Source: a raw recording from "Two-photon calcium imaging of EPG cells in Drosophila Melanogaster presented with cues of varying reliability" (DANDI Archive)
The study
The authors image EPG (compass) neurons in head-fixed Drosophila walking on an air-supported ball, with a bright stripe and/or wind as direction cues, to ask how cue reliability shapes the head-direction signal and how cues are combined and learned.

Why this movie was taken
It is one of a set of recordings from different flies around a switch between single cues, before any cue conflict; it was not chosen for what it shows. Adult female, fly 58, 60D05/GCaMP7f; GCaMP7f brightens with calcium. The protocerebral bridge runs across the frame; each half maps the full circle of directions. Top: fluorescence, mean of 12 planes. Bottom: same view, rise above each pixel's 20th percentile in the clip; leftover brain movement also shows there. 183 frames, 0 to 59.47 s, about 0.33 s apart (3 volumes averaged). Closed loop: stripe alone until 19.8 s, then wind alone. Ball heading (not visible): between -36 and 3° until 22.5 s, 42° at 24 s, 200° at 25.5 s, then 155 to 211°. Rigid in-plane motion correction, smoothing, fixed contrast; scale unknown; view may be rotated or mirrored.

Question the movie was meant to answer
Where in the bridge is EPG activity, and does its position, extent or brightness change with the fly's turns or the cue switch?

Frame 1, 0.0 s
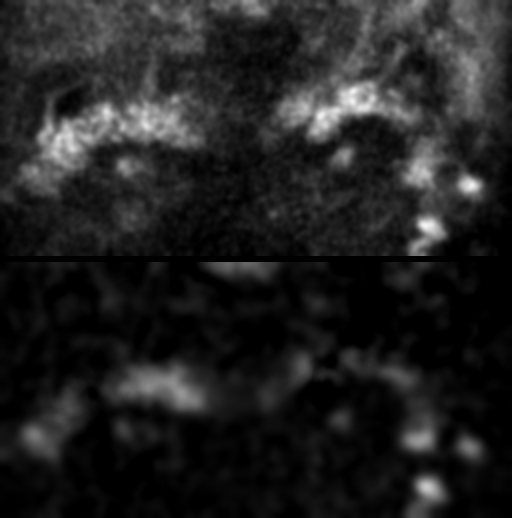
EPG neurons carry the fly's sense of heading. From other work, each one receives input in a wedge of the ellipsoid body and sends an axon to one glomerulus of the protocerebral bridge [PMC5440168]. Recurrent excitation and broad inhibition normally confine activity to one bump on the ring, which appears as a copy in each half of the bridge. Turning signals shift the bump, while visual and wind inputs to the ring anchor it. Here the stripe is the only external cue; wind will replace it at 19.8 s, testing whether the compass keeps a coherent heading.

The EPG arbors form two arches separated by a dim midline. Their raw fluorescence mixes GCaMP7f expression with calcium, so the rise above baseline is the better guide to activity. In one half, calcium is raised from the middle of the arch to its medial end and again at the lateral tip, with a weaker stretch between. In the other, it is strongest near the lateral end and faint medially. Since the two ends of each half represent neighbouring directions, this is probably one bump wrapping around. Of the bright spots beyond that lateral end, the nearest lies about where the lateral tip should be by symmetry with the other half, so it may be the last lateral glomeruli; the farther ones are more likely neurites or cell bodies. One frame cannot show stability.

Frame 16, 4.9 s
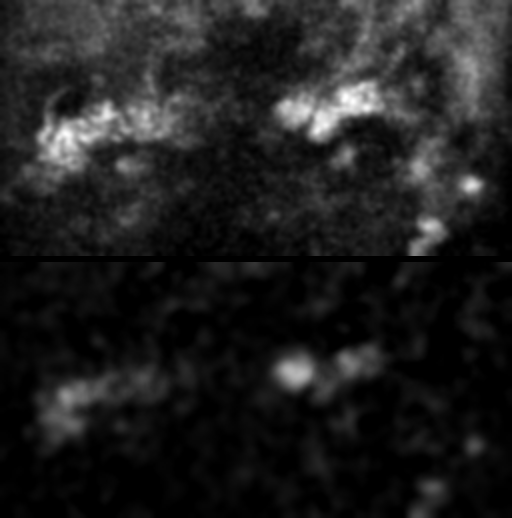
The compass bump appears to have shifted along the bridge while the stripe was still the only cue. In the half with the bright spots beyond it, EPG calcium was lateral, weakened around 1.6 s, rose mid-arch by 2.6 to 3.3 s, and is now strongest at the medial end. In the other half, the medial glomeruli dimmed and the remaining, broader activity lies toward the lateral part of the arch. Both halves therefore changed in the same direction across the bridge, as two copies of one ring bump should, which argues against brain movement as the whole cause and supports the earlier one-bump reading.

The displacement spans several glomeruli, probably more than 90°, yet the recorded heading changed by only about 17° and had settled by 4.5 s. Turning alone therefore probably cannot explain it: the bump was likely drifting against the stripe, perhaps through weak visual anchoring, although a quick turn and return between heading samples would be missed. Slow GCaMP7f decay may broaden the bump and hide some of its path.

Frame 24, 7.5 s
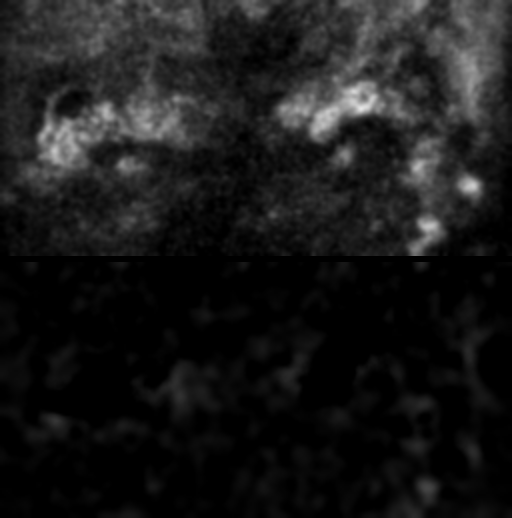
The compass bump stopped drifting, narrowed and then almost disappeared, with the stripe still the only cue. In the half without the bright spots, EPG calcium withdrew from the middle of the arch and concentrated at the lateral end by 5.9 s. In the other half, the mid-arch activity faded, leaving the medial end. The lagging sides faded while the leading peaks stayed put, so some of the earlier breadth was probably GCaMP7f still decaying along the bump's path.

Both peaks then weakened, and between 6.5 and 7.2 s fell close to baseline. This shared loss suggests the drive to the ring dropped, rather than the bump moving elsewhere, since no comparable peak replaced it. The ball heading has not changed by even a degree since 4.5 s, so the fly has stopped turning and has probably stopped walking. In other work, the EPG bump grows with turning speed and is larger when flies walk faster [PMC5440168], so a pause is the likeliest cause of the fade; forward walking itself is not recorded here. The arches remain recognisable, making a large focus shift unlikely. Weak residual firing could still hold a heading below detection.

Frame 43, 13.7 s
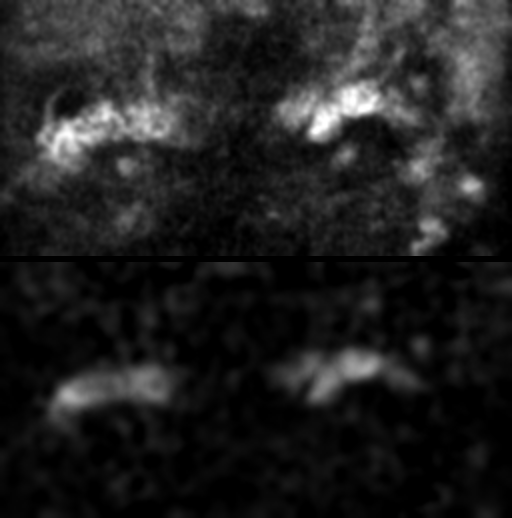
The EPG population stayed quiet for about five more seconds, then switched on abruptly and broadly, still with only the stripe as a cue. Neither half of the bridge rose clearly above baseline through 12.7 s. By 13.7 s, calcium had risen across most of both arches, so drive to the ring returned within about a second. The fly had not turned by more than a degree from 4.5 to 12.0 s and then turned about 18° by 13.5 s, so the restart coincides with renewed movement, which probably supplies the drive.

The activity did not simply return where it faded. The half without the bright spots is again strong laterally but also active through mid-arch, while the other now peaks mid-arch rather than at its medial end. With so many glomeruli active, a single heading is hard to read. Excitation may have outrun the inhibition that narrows the bump, or the bump may have swept quickly while GCaMP7f smeared its path. The bright spots did not brighten with the arbors, which argues against a general brightness change, though slight tissue movement may contribute.

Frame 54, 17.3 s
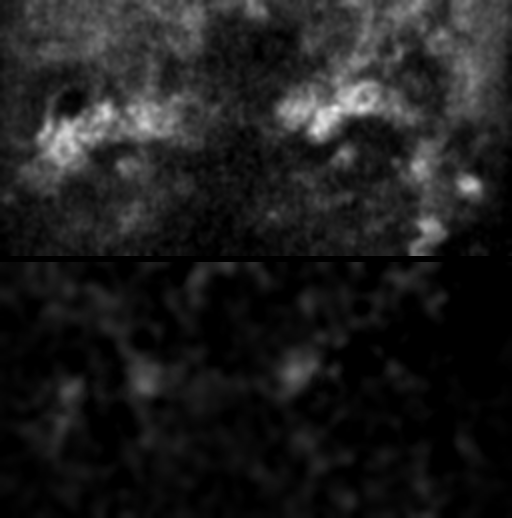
The EPG population could not sustain its broad burst and slid back toward quiet over about 3.5 s, with the stripe still the only cue. The fade was gradual, slower than the onset, so declining drive plus GCaMP7f decay is plausible. It did not leave one clean bump. In the half without the bright spots, the lateral glomeruli dimmed first and calcium was strongest mid-arch to medially around 16.0 to 16.7 s, then faded. The other half lost its mid-arch peak earlier and was weak by 15.7 s.

The two halves are not shifting together as copies of one moving bump would, so I would read this as uneven loss of activity rather than a heading shift. That makes the fast-sweep explanation for the burst less convincing. The small medial patch now in the half with the bright spots is faint and appears only at this moment; slight tissue movement could produce it. Unlike the earlier fade, this one is not explained by a standstill: the fly was turning slowly back, by roughly 20° between 13.5 and 16.5 s. So slow a turn evidently was not enough to keep a strong bump going, and one bump following it would have moved only about half a glomerulus, in both halves alike.

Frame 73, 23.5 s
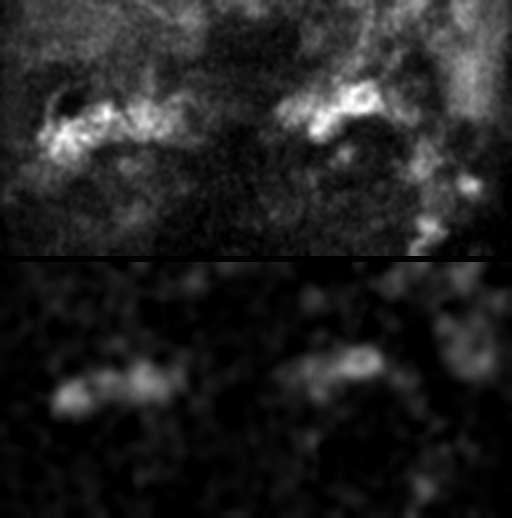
The EPG network recovered a readable bump before the cue switch, carried it through the switch, and is now moving it as the fly begins a large turn. At 18.3 s calcium rose at the lateral end of the half without the bright spots and medially in the other half. The medial patch I called possible tissue movement was therefore probably real activity. By 19.3 s, still under the stripe, the peaks had moved medially and laterally, respectively, a shift of roughly 100° or more while the fly turned only about 15°, so the bump was not yet following heading closely.

Losing the stripe and gaining wind at 19.8 s did not visibly relocate this pattern. Calcium strengthened through 21.6 s, perhaps from wind or arousal. Both copies then reversed, one extending laterally while the other moved from lateral to mid-arch, by about 50° in all. This began by 22.5 s, with heading still near 0°, but the later part accompanies the onset of the turn, so turning signals, drift and wind anchoring may all contribute. GCaMP7f decay probably leaves some trailing signal. Tissue outside the bridge also brightened at 23.5 s, suggesting brain movement, but that would not easily produce matching shifts in both halves.

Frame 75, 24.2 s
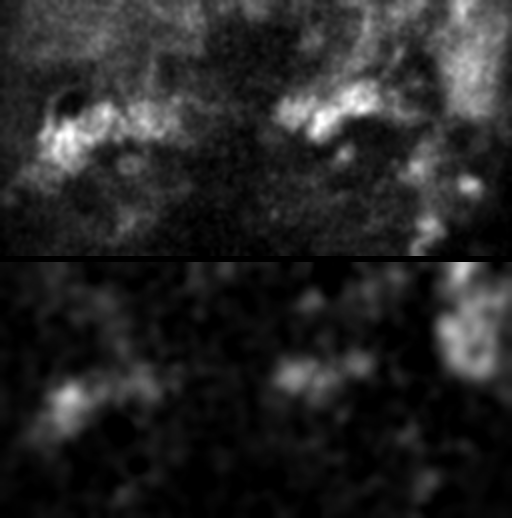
The compass bump is shifting further in the direction it took before the turn, now while the fly is turning with wind as its only cue. In the half without the bright spots, EPG calcium was still strongest toward mid-arch at 23.9 s, but by 24.2 s the lateral end dominated. The other copy went from mid-arch to the medial end in the same step. This agreement across the bridge fits rotation of one ring bump, probably driven by turning signals as heading passes about 42°.

The peaks moved roughly a third of an arch in about 0.3 s, and the centre of activity about 65 to 85°. At the average turning speed of this period the fly would cover only about 35° in that time, though its momentary speed is unknown. The new peak sites were already partly active, so activity may have been handed between them rather than sliding evenly, with weaker mid-arch calcium perhaps decaying GCaMP7f. Tissue beyond the bridge kept brightening, so brain movement probably distorts peak strengths, and one sample cannot establish that the new position holds.

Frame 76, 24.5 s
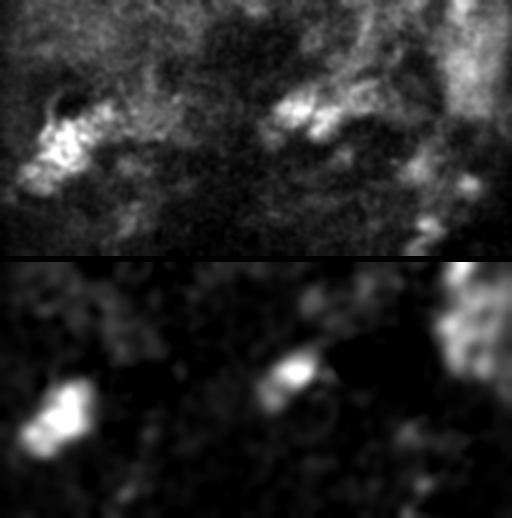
The EPG network has resolved its handover into one strong, compact bump while the fly turns with wind as its only cue. In the half without the bright spots, calcium rose sharply at the lateral end and spread toward the tip. In the other half it rose medially and reached the innermost glomeruli. The position seen at 24.2 s therefore held, with both copies edging further in the same direction. Average turning speed here is about 105° per second, so turning signals probably supply both the push and extra excitation; in other work, the EPG bump grows with turning speed [PMC5440168].

Mid-arch calcium fell below baseline in the same step; in the half with the bright spots it is even lower than during the earlier silence. This is what would be expected if the stronger bump recruits inhibition that actively silences its competitors. That loss is fast for GCaMP7f decay alone, so slight tissue movement may exaggerate it. Tissue beyond the bridge did not brighten comparably, however, which argues against a general brightness change.

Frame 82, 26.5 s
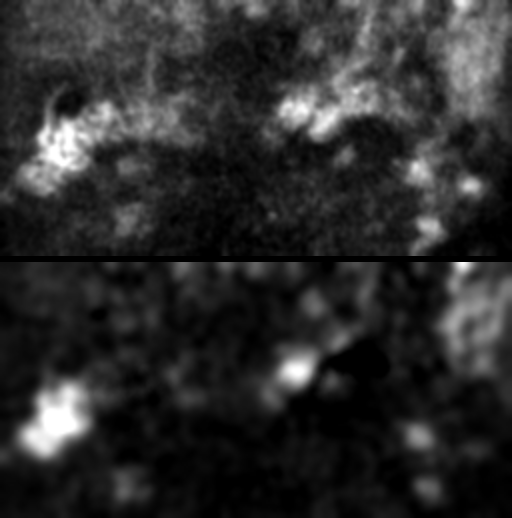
The compass bump is now holding its position with wind as the only cue. From 24.5 to 26.5 s, EPG calcium stays lateral in the half without the bright spots and medial in the other, with no step along either arch. Both copies strengthened to about 25.2 s, then weakened modestly, as expected if drive from turning eased once the fly stopped near 200°.

Taken over the whole turn, the compass followed the fly fairly well. Heading rose by about 205° between 22.5 and 26.5 s, and since 21.6 s the bump has moved by about 175° in both halves. Because each arch spans the full circle, the two nearly match, and they leave the offset between bump and heading changed by only about 30°. The path is less clear: the bump finished moving by 24.5 s, whereas heading went from 42° at 24 s to 200° at 25.5 s, so either most of that turn was over by 24.5 s or the bump ran ahead. This tracking could come from turning signals alone; wind may be helping, but neither the match nor the stability shows that.

Mid-arch glomeruli, deeply suppressed at first, crept back toward baseline, perhaps as inhibition recruited by the bump relaxed. Tissue beyond the bridge dimmed meanwhile, so settling brain movement could contribute.

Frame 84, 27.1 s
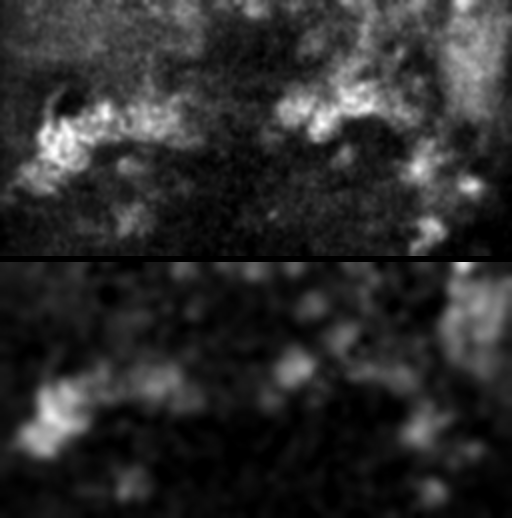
The compass bump is losing its dominance under wind alone, and glomeruli it had suppressed are becoming active. In the half without the bright spots, EPG calcium at the lateral end dropped in two steps, at 26.8 and 27.1 s, while mid-arch to medial glomeruli rose. In the other half, the medial peak weakened as a faint band appeared from mid-arch toward the lateral end.

The old peaks remained in place, so this is not a smooth slide. Falling drive after the turn may have relaxed the inhibition that kept competitors quiet, which fits the earlier creep back to baseline. The new activity also lies on matching sides of the two old peaks, close to where calcium was before the turn, so a second bump could be forming. The fly turned only about 11° between 25.5 and 27.0 s, and in the direction of the earlier turn, so turning does not call for activity back at that distant site. Opposite changes within each arch argue against general dimming, though tissue movement may contribute.

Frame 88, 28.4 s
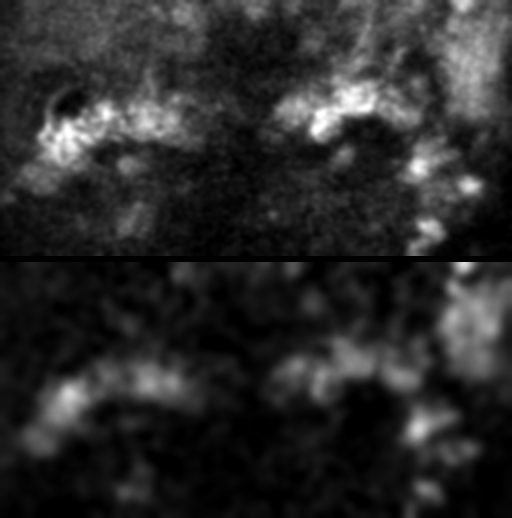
The compass bump has given way to broad, multi-peaked activity under wind alone, so the handover is still unfinished. In the half without the bright spots, EPG calcium faded at the lateral tip, leaving a weaker peak slightly inward, while the mid-arch to medial patch strengthened through 28.1 s. In the other half, the medial peak sank by 27.4 s and mid-arch and more lateral glomeruli filled in.

Both halves shifted weight in the same direction across the bridge, opposite to the jump at 24.2 s, as copies of one ring pattern should. The ring probably holds two competing directions, or one very broad bump, because inhibition is too weak to choose. Heading was almost steady, falling only from 211 to 205° between 27.0 and 28.5 s, so the new distant activity is not a response to turning.

The bright spot nearest the arch brightened in step with the opposite medial patch, as lateral glomeruli of this half should, which supports counting it as bridge, though tissue movement remains possible.

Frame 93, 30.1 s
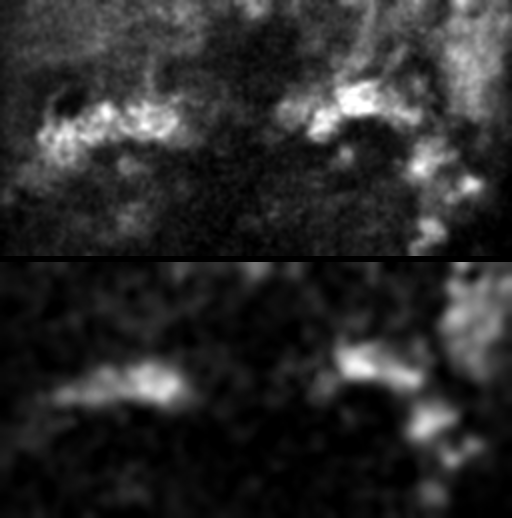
The EPG network has finished its handover under wind alone: the old bump is silenced and the competing one has won. The old site went first. By 29.4 s, EPG calcium had nearly gone from the lateral end of the half without the bright spots and from the medial end of the other. The survivors then strengthened through 30.1 s, medially in the first half with a weaker tail through mid-arch, and from mid-arch to lateral in the second. This order fits winner-take-all competition, in which losing the rival probably frees the winner from inhibition. Tissue beyond the bridge did not brighten alongside, so general brightening is unlikely.

In both halves the bump has been displaced by about 170° since 26.5 s, whereas the fly turned only about 15°, so the compass has lost the heading it carried out of the large turn. It is back near its position of about 21.6 s, although heading now differs by more than 150°. Wind was the only cue both times, so it is probably not yet anchoring the compass firmly.

The nearest bright spot dimmed slightly after 29.4 s while the opposite medial peak grew, so its match to the bump is imperfect.

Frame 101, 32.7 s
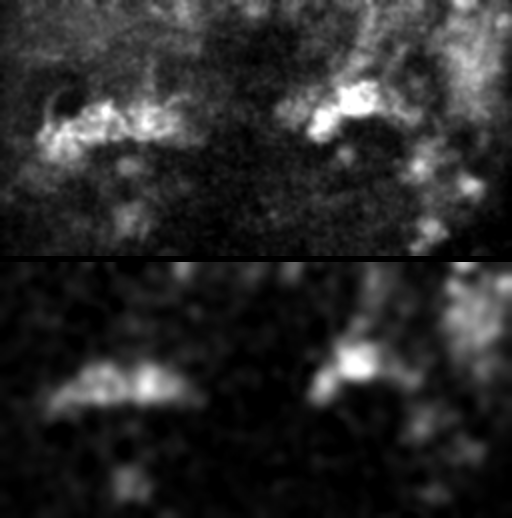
The winning EPG bump is now creeping along the bridge under wind alone, broadening rather than being replaced. In the half with the bright spots, the mid-arch peak holds while calcium drains from the lateral glomeruli and builds on the medial side, mostly by 32.3 s. In the other half, the medial peak persists, but from about 31.4 s mid-arch strengthens and activity then reaches toward the lateral end. Both copies shift weight in the same direction, as one ring bump should, and opposite to the last handover. This gradual recruitment of neighbours over about two seconds looks like a slide, unlike the earlier jumps.

Turning does not explain its start. Between 30.0 and 31.5 s heading fell by about 39°, which, going by the large turn, should have pushed the bump the other way; instead it hardly moved. The clearer creep, about 25° in both halves, comes after 31.4 s, as the fly begins to turn slowly back. Turning back, drift or a slow pull from wind could each contribute.

The nearest bright spot faded with the adjoining lateral glomeruli, which again makes it plausible as bridge. However, its neighbours also dimmed, and a process above the arch and a spot below the opposite arch brightened, so slight tissue movement may contribute.

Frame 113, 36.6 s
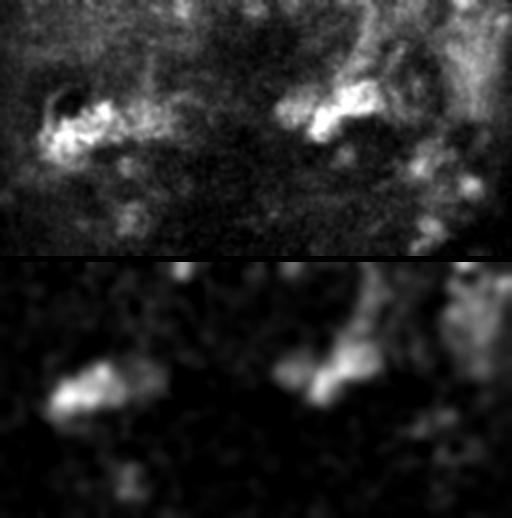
The compass bump paused, then resumed its slide under wind alone, still in the direction set around 31 s, and the fly's turning did the same. Through about 34.0 s the bump held nearly steady, with EPG calcium strongest medially in the half without the bright spots and mid-arch in the other, while heading stayed near 165°. From 34.6 s the first half's lateral glomeruli rose, overtaking the medial peak by 35.9 s, and the medial group collapsed by 36.6 s. The second half followed slightly later: its lateral tail faded, its mid-arch peak weakened and its innermost glomeruli switched on. Over the same time heading rose from 166° at 34.5 s to 183° at 36.0 s.

That is the turn direction that moved the bump this way during the large turn, so turning signals are the likeliest cause. The bump moved about 60°, though, roughly three times the turn, so a drift or a wind pull toward its post-turn place may add to it. Intervening glomeruli stayed active throughout, so this is probably one broad bump reweighting its neighbours, with the trailing side inhibited last, rather than another distant rival winning. Opposite changes within each half argue against brain movement as the main cause.

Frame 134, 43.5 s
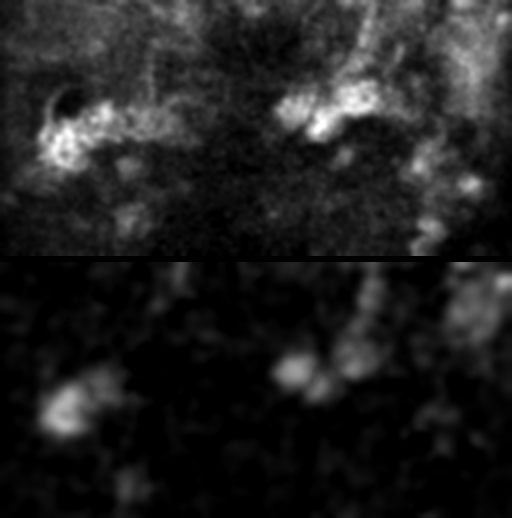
The EPG bump slid most of the way to its post-turn position, slipped partly back, then returned, all under wind alone. By 39.9 s it was compact, with calcium at the lateral end of the half without the bright spots and the medial end of the other, about one glomerulus short of its place at 26 s. Heading had meanwhile climbed back to about 205°, as it was then, so the bump and heading are nearly back in register. By 41.2 s activity had spread medially in the first half and mid-arch had become strongest in the second, so both copies retreated together, as heading fell back from 208 to 197°. By 43.5 s the lateral and medial ends dominated again, but more weakly.

The slide and the retreat both go in the directions the turns predict, although the bump moved further than the fly. The last return does not: heading was 197° at both 42.0 and 43.5 s. It came with falling peaks, so reduced drive may have dropped the flanks below detection, rather than the bump being pushed or sharpened by inhibition. The repeated position at a similar heading modestly favours a wind-linked location, loosely held, but turning signals could give the same result.

The nearest bright spot rose and fell with the retreat, which again supports counting it as lateral bridge, though tissue movement could contribute.

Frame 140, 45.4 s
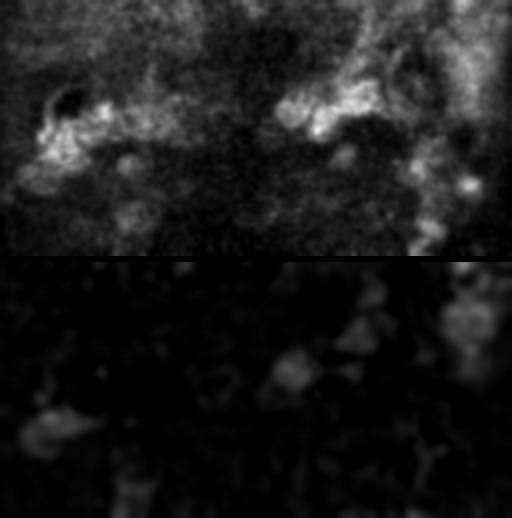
The compass bump is fading almost in place under wind alone, as the EPG network loses drive. From 43.5 to 45.4 s, EPG calcium falls together at the lateral end of the half without the bright spots and medially in the other half, and no rival peak rises. This continues the weakening seen by 43.5 s. The flanks toward mid-arch sink first, leaving a weak patch near the lateral tip and another at the innermost glomeruli. That may be a small outward shift, but loss of the weaker flanks or slight tissue movement could look the same. Tissue beyond the bridge stays bright, so general dimming is unlikely.

The gradual fall fits declining firing plus GCaMP7f decay. Heading has stayed within a degree since 42.0 s, so, as in the fade around 7 s, the fly has stopped turning and has probably paused. The bump occupied and faded from this position around 7 s too, under the stripe and with a very different heading, so my case for a wind-linked location was too strong: the ring may simply favour this site, or a fading bump may shrink toward it.

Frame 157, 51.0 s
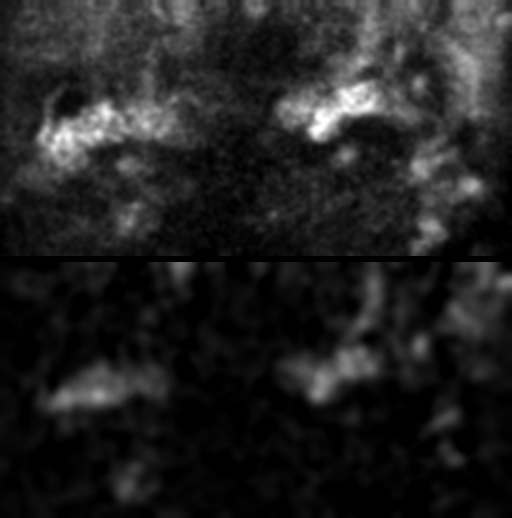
The EPG population went quiet again under wind alone, then switched back on broadly within about a second. The old bump kept fading where it was, and by 49.0 s neither half stood clearly above baseline. The arches were still recognisable in raw fluorescence, so a large focus loss is unlikely. Faint calcium returned by 50.0 s; by 51.0 s, it spans lateral to medial glomeruli in the half without the bright spots, strongest from lateral to mid-arch, and peaks mid-arch in the other, with a weaker medial end.

This closely resembles the burst at 13.7 s under the stripe, even in its mid-arch centre, although heading differs by about 230°. Again the silence falls within a standstill: heading stayed at 197 to 198° from 42.0 to 49.5 s and had begun to change by 51.0 s. These silences and restarts therefore probably follow the fly's stopping and starting rather than either cue. The peaks did not return to the outermost lateral and innermost medial sites that faded last, so the quiet ring may have held its heading poorly. With heading barely changed, the breadth suggests excitation outrunning inhibition. Small shifted patches beyond the arch indicate some tissue movement, but hardly explain the rise in both halves.

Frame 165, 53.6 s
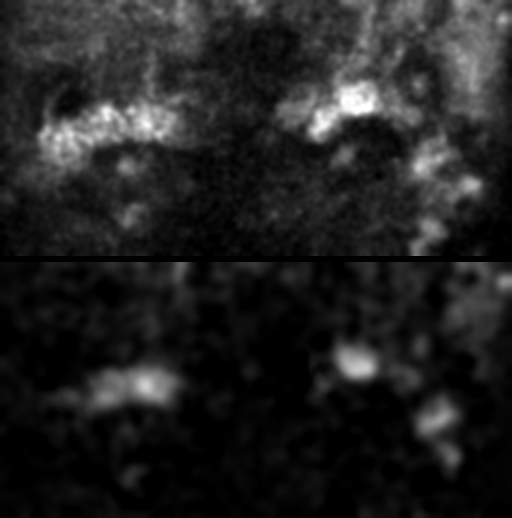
The EPG network has narrowed its broad restart into a readable bump under wind alone, though not in one smooth step. From 51.0 to 52.0 s, EPG calcium drained from the lateral end of the half without the bright spots and built up medially, while the other half lost its medial end and kept its mid-arch. Both halves then sagged through 52.6 s before strengthening by 53.3 to 53.6 s into a medial peak with a mid-arch shoulder, and a compact mid-arch peak. Inhibition probably recovered enough to silence the trailing flank, and renewed drive then amplified what remained.

The nearest bright spot rose as the opposite medial glomeruli took over, again supporting it as lateral bridge. However, it kept brightening while the arches sagged, and the process above the arch dimmed, so tissue movement may contribute.

The centre of activity moved by about 50 to 60° while heading rose from 193° to 209° at 52.5 s, a turn that should have moved the bump the other way, so turning probably did not place it here. The bump is now near its 30.1 s position, also roughly that of 21.6 s at a very different heading. It is also well away from where it sat at 26 and 40 s, when heading was close to the present one, which weakens a fixed wind-to-compass mapping.

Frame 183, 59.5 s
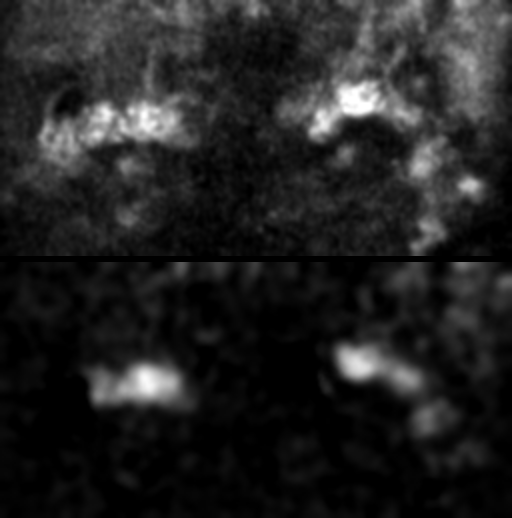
The EPG network nearly lost its bump again under wind alone, but this time it recovered close to where it had faded. From 53.6 to 56.5 s, EPG calcium sank in both halves, leaving a weak medial peak in the half without the bright spots and a diffuse mid-arch patch in the other. Activity spread faintly into the flanks, as expected if falling drive also relaxed inhibition. By 57.5 s both peaks were growing again, and by 58.5 s the second half was also strong in its more lateral glomeruli, which then eased by 59.5 s while mid-arch led.

Because the dip was incomplete, residual firing probably preserved the heading, whereas the broad restart at 51.0 s followed near silence. Heading stayed between 195 and 202° but kept changing by a few degrees, so the fly was nearly straight or slow rather than plainly stopped; that could explain a partial loss of drive. The lateral recruitment may reflect the slight fall in heading at the end, or drift.

The nearest bright spot stayed bright through the dip, as did the innermost glomeruli of the opposite half, but it dimmed as the arches strengthened. Its identity as lateral bridge is therefore still likely from its position but not proved by its activity.

